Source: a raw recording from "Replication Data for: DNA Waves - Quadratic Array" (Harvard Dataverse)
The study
Cell-free polymer biophysics. Solutions of purified, fluorescently stained DNA are pushed by pressure through a microfluidic channel holding a square array of fixed micropillars and filmed by widefield fluorescence. DNA length (1 to about 166 kbp), concentration, buffer and pressure vary between recordings. Nothing is alive or enzymatically active.

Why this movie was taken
It is one condition of that series: phage lambda DNA (48.5 kbp), 400 ng/µL in 5x TE with beta-mercaptoethanol (inferred 3%), nominal pressure 750 mbar, field at the start of the array (inferred from the file name). Grey is DNA-bound dye (YOYO-1 per the paper); brightness roughly follows local DNA amount and illumination. Pillars (about 18 µm pitch) and walls are dark. The record does not identify the striped strip at the left edge. 4x objective, about 4 µm/pixel (inferred), single panel, no printed clock or scale bar. 450 consecutive raw frames, 21.0 ms apart, exposure 19 ms, 25.26 to 34.71 s of a 60 s recording. Pressure switching times and flow direction are not recorded. Fluid can pass several pillars between frames, and single molecules are not resolved. Contrast is fixed for this movie (gamma 0.8) and not comparable with others. The excerpt was not chosen for its content and may be uneventful.

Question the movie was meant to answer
How is DNA fluorescence distributed across this part of the array at this pressure, and does it change over time?

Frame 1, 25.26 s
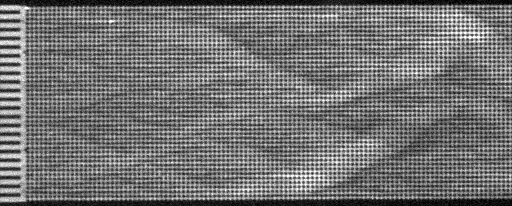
The system is a crowded solution of lambda phage DNA being pushed through a square lattice of fixed micropillars, with no cells or enzymes. Each 48.5 kbp molecule rests as a coil about a micrometre across, but its contour is roughly 16 µm, close to the pillar pitch. At 400 ng/µL, neighbouring coils should overlap well beyond the point where they act independently. Flow between pillars stretches the chains and entropy recoils them. When stretching outpaces recoil, stored elastic tension can destabilise the flow even though inertia is negligible, and in other work on these arrays DNA solutions form travelling waves. The recording tests whether DNA stays evenly spread at this pressure, and whether its distribution changes over time.

At this moment DNA fills the gaps between pillars but is already unevenly distributed. Oblique bands of stronger YOYO-1 signal span many pillar rows, some slanting one way and some the other, and several have an abrupt, DNA-poor flank. Contrast is weaker near the striped strip and stronger farther into the array. Fine streaks along the rows suggest that neighbouring lanes carry different amounts of DNA. Such long-range order probably reflects collective elastic flow, although one frame cannot show motion, direction or chain stretching.

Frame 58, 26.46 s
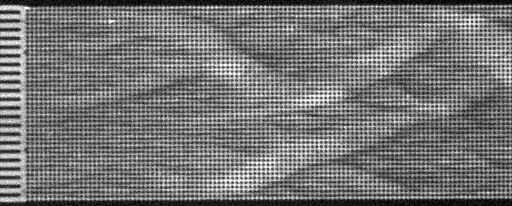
The DNA pattern is travelling through the array, away from the striped strip, and its favoured slant has already changed. Descending bands lead at about 25.5 s, but by 26.3 s rising ones carry most of the contrast. The enriched band near the upper wall moves steadily to the far end of the field at about 57 pillar spacings, or roughly 1 mm, per second. A lower-wall band manages about 48, while the pillars and one bright spot stay fixed. The bands present now are therefore mostly replacements, although their layout recalls the earlier one. Fresh bands emerge faintly in the first part of the array and strengthen as they advance.

Their sharp, DNA-poor flank leads and a diffuse tail follows. Where oppositely slanted bands meet, they join into V-shaped fronts, with strong YOYO-1 signal at the junction in mid-array. This supports collective elastic waves: in matching arrays the crests carry more DNA, more stretched and oriented together [PMC10893274], so tension probably spreads between lanes and local flow gathers or thins the DNA. Flow is probably also away from the strip, but band speed need not equal fluid speed, and pressure history cannot be read here.

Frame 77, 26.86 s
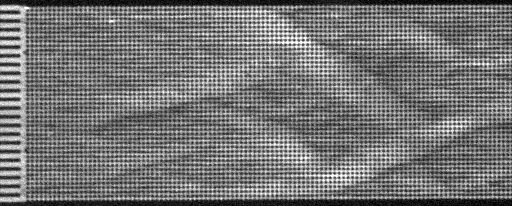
The elastic waves keep travelling away from the strip while reorganising on the way. The DNA-rich patch near the lower wall advances at 55 to 60 pillar spacings per second, faster than the roughly 48 of the lower-wall band seen earlier. Over that time it gains an oppositely slanted arm, which closes into a new V-shaped front beside it. The mid-array junction does the reverse: its YOYO-1 signal fades within about 0.2 s, leaving DNA-poor, streaky lanes behind it, so a junction is a passing meeting of waves and not a fixed trap. Another band gains DNA near the upper wall, and a slanted one strengthens in the first part of the array.

Fluid may move faster than the bands. In a companion 25 mbar recording, faint DNA texture drifts at about 4 spacings per second; scaled with pressure, fluid here would reach roughly 110, about twice the wave speed. A chain would then pass each pillar in about 10 ms, whereas work on matching solutions uses a nominal relaxation time of 1.4 s for lambda DNA [PMC10893274]. Chains would therefore reach each pillar still stretched, and accumulated tension probably amplifies small differences between lanes into new bands.

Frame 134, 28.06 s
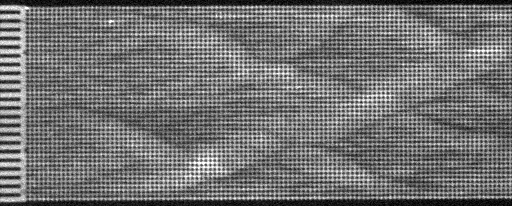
The waves briefly favour one slant and then return to a crossing pattern. At about 27.3 s several short DNA-rich bands share the slant that runs from the lower wall near the strip toward the far upper end. By about 27.7 s they have lined up into one nearly straight front spanning roughly 80 pillar spacings, with a sharp DNA-poor lane ahead of it, while most oppositely slanted bands have faded. The older band near the upper wall leaves the field at close to the same 50 spacings per second.

By 28.06 s new opposite arms have strengthened in the first half of the array, and one meets the long front near the lower wall, where YOYO-1 signal brightens at the junction. At this speed everything in that half was renewed during the interval, so bands are being regenerated, not left over. The alignment suggests that stretched chains couple neighbouring lanes, probably letting one wave orientation temporarily outgrow the other, although pressure fluctuations at the inlet could also contribute.

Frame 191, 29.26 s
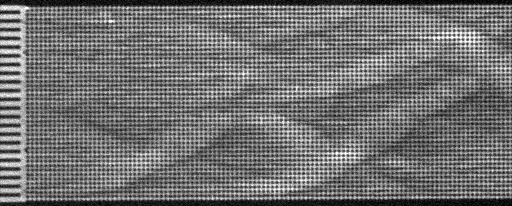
The waves keep crossing without settling into one slant, so the earlier alignment was a passing state. The old lower-wall junction loses its opposing arm and advances as one of two parallel DNA-rich bands by about 28.5 s. The band behind it travels at 45 to 50 pillar spacings per second. It meets a strengthening opposite arm by 29.26 s, and YOYO-1 signal concentrates at their junction. Near the upper wall, another DNA-rich patch crosses mid-array and becomes the apex of two oppositely slanted arms. Only about the first ten spacings from the strip stay comparatively even; rising and descending arms are already distinct 15 to 30 spacings in.

The upper patch can be followed for about 0.8 s, less than the nominal 1.4 s relaxation used for lambda DNA in matching solutions [PMC10893274], so stretched chains could remember the flow for as long as a crest lasts. That does not prove elastic memory: DNA diffuses slowly across tens of micrometres, so flow could simply carry an uneven patch along. Brightening where arms meet points instead to active gathering. In matching arrays DNA builds up in, and is shed from, paired vortices in the gaps between successive pillars [PMC10893274], and passing crests probably synchronise such cycles across lanes. Overlap of two DNA-rich bands would also add signal.

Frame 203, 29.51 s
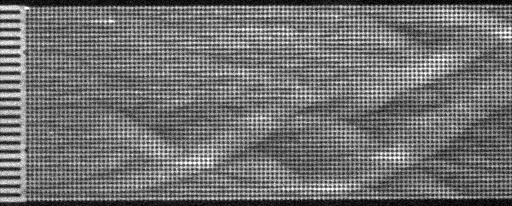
The wave pattern renews itself behind older fronts. In the first third of the array, the DNA-rich band gains an oppositely slanted arm behind a sharp DNA-poor lane, and YOYO-1 signal brightens where they meet. This new junction trails the older one by about 45 pillar spacings. Both advance 11 to 12 spacings in 0.25 s, close to earlier speeds, so the gap holds. Similar junctions would pass a given pillar roughly once a second if this continued, perhaps a preferred wave spacing, though two crests cannot establish a rhythm.

The mid-array patch now lies where an earlier one lay, but the earlier crest moved on and faded, while another brightened there from about 29.43 s. Farther along, a band intensifies beneath a new DNA-poor lane as the upper apex reaches the field's end. Gain at some crests and loss at others argues against simple carriage of a fixed pattern; elastic tension probably redirects flow between lanes, but chain stretch remains unseen.

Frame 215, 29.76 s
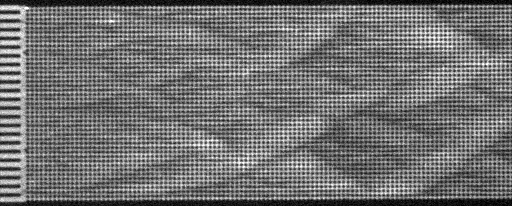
The waves squeeze DNA into a short-lived jet-like streak where two arms converge near the far end. As an oppositely slanted arm closes in from the upper side, the DNA-rich band narrows from many lanes to a few by about 29.64 s. Its tip then runs ahead at roughly 80 to 90 spacings per second, against about 43 for the arm behind. By 29.76 s the streak has weakened and a broader V-shaped front remains. If the tip is carried DNA, fluid in those lanes briefly outran the wave, probably because tension in the converging arms funnelled flow into them; successive brightening of lanes could look similar.

In the lower half, the older junction fades into its band by about 29.68 s, and the trailing one dims after advancing about 11 spacings, so neither holds its DNA. At the lower wall, a downward arm now meets an upward one at a DNA-rich patch. The wall may reflect waves, helping sustain both slants.

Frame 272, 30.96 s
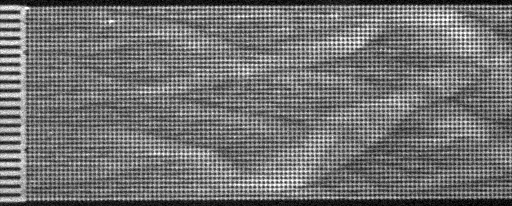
The crossing waves first organise into one large wedge, then break up and rebuild. By 30.16 s two long, oppositely slanted DNA-rich bands, one from each wall, converge toward the far end behind DNA-poor lanes. The bright YOYO-1 streak near their meeting point largely fades by 30.35 s, before the wave speed would carry it out of view, so DNA gathered there spreads out again.

The upper band splits into two patches. The one by the wall travels slightly faster and closes on the inner one, making a broader, steeper front by 30.96 s. Uneven speed along a crest suggests that local flow, probably set by chain tension, reshapes waves as they travel.

Near the lower wall, successive crests pass the same place about 0.6 s apart, so my once-a-second estimate was too regular. The latest rising band was clear there by 30.56 s, before a descending arm visibly joined it. That weakens simple wall reflection and suggests that new bands can also grow from small differences upstream.

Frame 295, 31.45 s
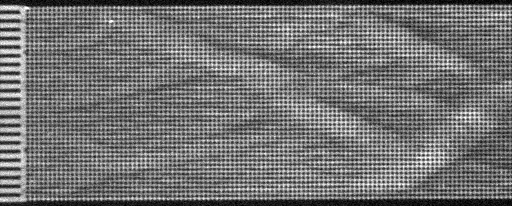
The waves switch to favouring the slant that descends from the upper wall, the mirror of the alignment seen near 27.7 s. Rising bands in the upper half fade by about 31.2 s, and the steep front at the upper wall leaves the field. Short descending segments then strengthen from 31.28 s and appear to join end to end by 31.45 s, forming a DNA-rich crest some 50 spacings long behind DNA-poor lanes. Because either slant can win, a fixed bias in the array is unlikely; tension shared between stretched chains probably amplifies whichever orientation gets ahead.

The rising band from the lower wall persists, its foot advancing about 25 spacings in 0.49 s, again near 50 per second. Its trailing descending arm fades by about 31.36 s, while the strongest YOYO-1 signal shifts from the wall to separate patches along the crest. The crest therefore outlives its junction while DNA is redistributed along it, probably by uneven flow between lanes, although patches arriving from upstream could contribute.

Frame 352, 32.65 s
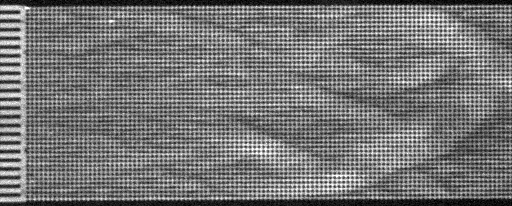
The descending slant loses its lead, and the waves rebuild a wedge spanning most of the channel. By 31.85 s a rising DNA-rich band has strengthened behind the old one, joining a descending arm near the lower wall. It advances at about 45 spacings per second, but its brightest patch manages only about 38, slipping back along the crest toward the wall. That patch is therefore where the arms cross, with DNA probably entering and leaving it.

Higher up, the long descending crest steepens by 32.65 s because its wall end outruns the inner part, which keeps near 50. Where the rising arm reaches it, YOYO-1 signal briefly concentrates in a streak about one lane wide at 32.25 s, then broadens into the wedge's apex. Unlike the earlier streak, this tip does not clearly outrun the waves, so converging arms need not launch a fast jet. Stretched chains probably couple flow across lanes, but inherited upstream patches remain possible, and another descending arm is already strengthening behind.

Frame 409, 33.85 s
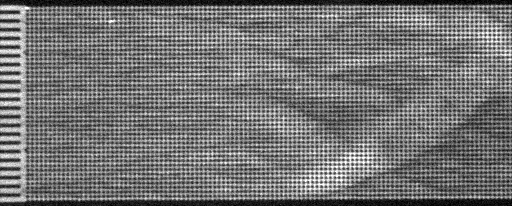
The old wedge leaves, and the waves build another from two crests that grow in different ways. Descending DNA-rich segments behind it line up into one crest by 33.26 s, and its brightest patch pauses, shifting back along the crest toward the upper wall before running on at 50 to 60 spacings per second. Meanwhile the older lower-wall junction fades by 33.26 s, before its speed would carry it out of view.

In the first half, separate rising patches become one strong crest by 33.45 s, travelling near 50 spacings per second behind a broad DNA-poor region. Its upper end extends past the fading descending arm and nears the other crest by 33.64 s. YOYO-1 signal peaks there before a new descending arm visibly joins from behind, so gathering does not require a junction. Stretched chains probably amplify uneven flow along a single crest too, although patches arriving from upstream could merge. The array near the strip remains comparatively even, so contrast still develops downstream.

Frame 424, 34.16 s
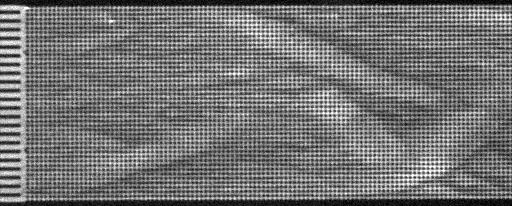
The waves return to favouring the descending slant in mid-array, while the next rising wave takes shape behind a DNA-poor lane. A weak descending arm strengthens from about 33.9 s into a DNA-rich crest some 45 spacings long, travelling near 50 spacings per second. It runs parallel to the older descending arm, whose brightest patch manages only about 39, slipping back along its crest toward the upper wall. The junction ahead advances at about 55 and stays bright while shifting toward the lower wall, so crests again redistribute DNA unevenly.

In the first part of the array the lane loses DNA first: it is clearly darker by 33.97 s, while the rising band behind it emerges only from about 34.02 s. Depletion preceding gathering fits work on matching arrays, where DNA-poor zones between pillars precede the vortices and their collapse [PMC10893274], though upstream differences could arrive in that order too. By 34.16 s a short descending arm meets the rising band 20 to 25 spacings from the strip, about as close as similar meetings near 28 and 29.3 s. The distance needed for visible contrast therefore varies from wave to wave. This junction trails the older one by roughly 68 spacings, against 45 earlier, further weakening the idea of a fixed wave spacing.

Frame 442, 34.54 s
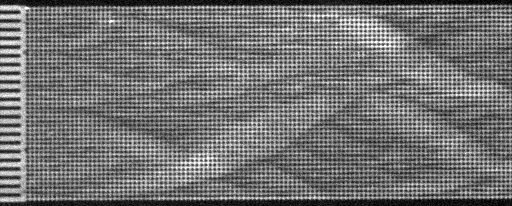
The waves regain a balance of both slants as DNA gathers into the young rising wave and the older junction disperses. The rising crest extends and strengthens toward mid-array, where by 34.54 s its upper end nears the inner descending crest, so the two arch over a broad DNA-poor region. Its foot advances at about 45 spacings per second, but the brightest YOYO-1 patch manages only about 40 while its trailing arm strengthens. As before, the patch probably marks the arms' crossing rather than a fixed parcel of DNA.

The older junction near the lower wall breaks up by about 34.3 s, well before it would leave the field.

The outer descending crest steepens and brightens near the upper wall, its wall end advancing at about 60 spacings per second against roughly 40 farther down. The rising foot shows no such speed-up, so proximity to a wall alone is not enough. Uneven tension between stretched chains probably speeds some lanes, although flow differences inherited from upstream remain possible.

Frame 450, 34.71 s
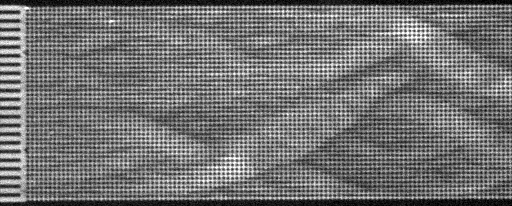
The waves organise into two nested wedges as rising arms reach both descending crests. A new rising arm, faint at first and clear by about 34.65 s, sharpens above a DNA-poor lane and meets the outer crest near the upper wall. Below it, the long rising crest extends to the inner descending crest, closing the arch over the DNA-poor region. The outer crest's brightest patch keeps a steady distance from the wall and advances at about 59 pillar spacings per second, so its earlier wall-side speed-up persists. That crest was already DNA-rich before the new arm sharpened, which again suggests gathering can precede a junction. The lower junction stays compact and bright at about 47 per second.

Across this excerpt, DNA never settles into an even or fixed distribution: crests move away from the strip, disperse and are replaced. Elastic tension shared between overlapping, stretched chains remains the likeliest cause, but neither chain stretch nor the pressure history is visible, so inherited upstream differences cannot be excluded.

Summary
Overlapping, dye-stained lambda DNA chains flow through a fixed pillar lattice. Fluid moving between pillars should stretch each chain faster than it can recoil, and shared elastic tension probably turns small flow differences into collective waves. From 25.26 s, DNA is already gathered into oblique crests of both slants. These travel away from the striped strip at about 48 pillar spacings (roughly 0.9 mm) per second, and near 55 along the upper wall, usually behind a sharp DNA-poor flank.

Crests strengthen downstream, meet in V-shaped junctions, disperse and are replaced. The favoured slant alternates: rising near 26.3 and 27.6 s, descending near 31.45 s, rising again near 33.5 s and descending near 34.1 s. A narrow streak briefly outruns its wave near 29.64 s. Large wedges form by 30.16, 32.65 and 33.64 s, and two nested wedges close the excerpt at 34.71 s. The system keeps renewing its pattern without visibly settling.

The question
The movie answers the descriptive question clearly for this field and these 9.5 s: DNA fluorescence is uneven and changes continually. DNA-rich crests, DNA-poor lanes and fine streaks cross the array at 25.26, 28.06, 30.96, 33.85 and 34.71 s, with different arrangements each time. Fluctuation is weakest beside the strip (about 3% of the mean), rises along the array and levels off near 12% from about 70 spacings in. That agrees with a matching array, where waves needed about 50 pillar rows to form [PMC10893274]. The distance at which each crest appears varies, with arms distinct within about 25 spacings at several times.

It answers the cause only partly. Brightening and fading along crests argue against a fixed pattern simply being carried through, but chain stretch, fluid velocity, pressure history and upstream DNA are unseen. In matching arrays, crests carry more DNA, stretched and oriented together, and DNA builds up in and is shed from vortices between pillars [PMC10893274]. Companion mid-array recordings place this pressure in a trend: fluctuation is below 1% at 25 mbar, 2% at 250 mbar and 14% at 1000 mbar, where crests run at about 64 spacings per second. One recording per pressure cannot fix a threshold.

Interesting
1. Bright DNA patches at several junctions slip back along their crests (about 38 against 45 to 48 spacings per second near 31.85 s). DNA may pass through a crest as through a traffic jam. Faint texture at 25 mbar drifts at about 4 spacings per second, so flow proportional to pressure would move fluid here at roughly 110, about twice the wave speed. Confidence is moderate, since the moving crossing point of two arms would also slip and the scaling is assumed. Sparse tracer beads or differently labelled DNA would separate fluid speed from wave speed.

2. Crests sometimes gather DNA before an opposing arm is visible (33.64 and 34.71 s), and one lane lost DNA before the crest behind it emerged (33.97 s). Single crests may amplify themselves, with depletion leading and junctions adding to the gathering. Confidence is low to moderate because faint arms or upstream patches could be missed. Imaging upstream, with matched velocity and chain-stretch maps, would test this.

3. Slant dominance reverses repeatedly within 9.5 s, suggesting two competing wave orientations without a fixed bias; circular pillars are reported to give both with equal probability [PMC10603618]. Confidence is moderate for the alternation and low for what triggers it. Longer recordings with logged pressure, analysed by spatial Fourier transform, would reveal switching statistics. Shorter DNA or dilution should weaken the waves if elasticity drives them.

